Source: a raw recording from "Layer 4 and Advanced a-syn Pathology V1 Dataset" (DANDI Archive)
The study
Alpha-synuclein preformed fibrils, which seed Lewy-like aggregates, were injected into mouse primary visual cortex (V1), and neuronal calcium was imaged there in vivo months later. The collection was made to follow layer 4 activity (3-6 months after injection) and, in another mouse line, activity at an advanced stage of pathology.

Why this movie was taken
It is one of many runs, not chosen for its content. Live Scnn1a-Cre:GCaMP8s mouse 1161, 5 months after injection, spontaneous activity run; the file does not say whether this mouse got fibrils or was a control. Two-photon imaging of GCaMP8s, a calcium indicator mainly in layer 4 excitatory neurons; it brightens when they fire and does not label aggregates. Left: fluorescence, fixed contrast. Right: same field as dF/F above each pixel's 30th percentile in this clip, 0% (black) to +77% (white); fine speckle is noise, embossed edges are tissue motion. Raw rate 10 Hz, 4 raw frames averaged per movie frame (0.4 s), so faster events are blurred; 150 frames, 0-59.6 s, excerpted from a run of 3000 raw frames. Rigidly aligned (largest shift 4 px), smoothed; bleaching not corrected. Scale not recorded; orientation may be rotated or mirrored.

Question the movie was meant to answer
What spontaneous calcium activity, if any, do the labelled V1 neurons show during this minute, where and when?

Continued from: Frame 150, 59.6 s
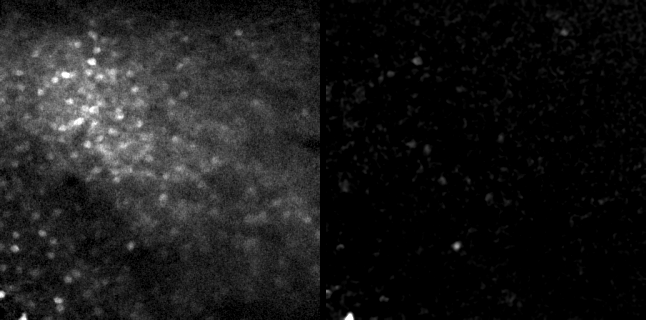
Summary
The labelled V1 neurons, mainly layer 4 excitatory cells, turn spikes into calcium entry that brightens GCaMP8s. Over the minute small, changing sets of neurons fired while most stayed near baseline. One cluster neuron was active for most of the first 21.6 s, with a pause near 10 s, and then stayed silent; a flank neuron fired in separate bouts at 0, 5 and 16 s. The strongest sparse-group neuron across the dark gap began at 6.4 s and returned repeatedly until 43 s. Somatic activity thinned almost to silence near 30.8, 44.0, 46.0-46.8, 50.4-51.2 and 57.6 s, rebuilding between. A staggered set of strong somata was recruited at 52.4-54.4 s, and few remained raised at 59.6 s.

The diffuse signal lifted by about 14-24% at 7.2, 10.4, 12.8, 20.4, 23.2, 34.4, 42.4 and 52.4 s. Somata and surroundings brightened together, and at 10.4 s cell outlines did not change, so shared neuropil calcium is the likelier main source. Movement probably adds to several lifts, most clearly at 34.4 s. Similar lifts, up to 16-17%, occur with steady outlines in two other recordings of this mouse.

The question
The movie answers the question partly. It clearly shows sparse, staggered spontaneous calcium transients in individual neurons, in both the dense cluster and the sparse group across the gap, with fewer in the outer tissue. The best evidence is strong somata against quiet surroundings: the cluster and flank neurons at 0.0 s, the sparse-group neuron at 10.8 s, and the isolated neuron across the gap at 28.8 and 59.6 s. The group at 53.2-54.4 s shows looser co-activity. No network-wide somatic burst appeared, but tissue-wide neuropil activity probably did. Without a calcium-independent marker, axial focus shifts and blood absorption cannot be excluded, and weak rises and border somata stay uncertain. Spike counts, fast synchrony and any alpha-synuclein effect cannot be determined.

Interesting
1. A few neurons carry much of the activity. Among 34 tracked active somata, five supply about 59% of the strong-transient time, while many bright cluster cells stay flat. Confidence is moderate: bright neuropil and a percentile baseline can hide cluster transients. Neuropil-corrected traces from the full run, with targeted electrical recording, would test this.

2. Diffuse signal climbs before cell outlines smear, at 33.6-34.0, 40.8-42.0 and from 51.6 s. Arousal-linked input to neuropil may precede movement. In layer 2/3 of V1, neuropil fluctuations are known to be much more coherent than those of somata (PMC5519560). Confidence is low to moderate, as slow focus drift fits too. Pupil and locomotion tracking with a calcium-independent marker would separate them.

3. Neighbouring sparse-group neurons swap roles at 23.6-28.0 s, one fading while the other stays high, then reversing. They may share input but differ in excitability or inhibition. Confidence is low to moderate, from a few events partly near movement. Pairwise correlations in still periods and paired recordings could test it; comparing known fibril and control mice would show whether pathology alters it.

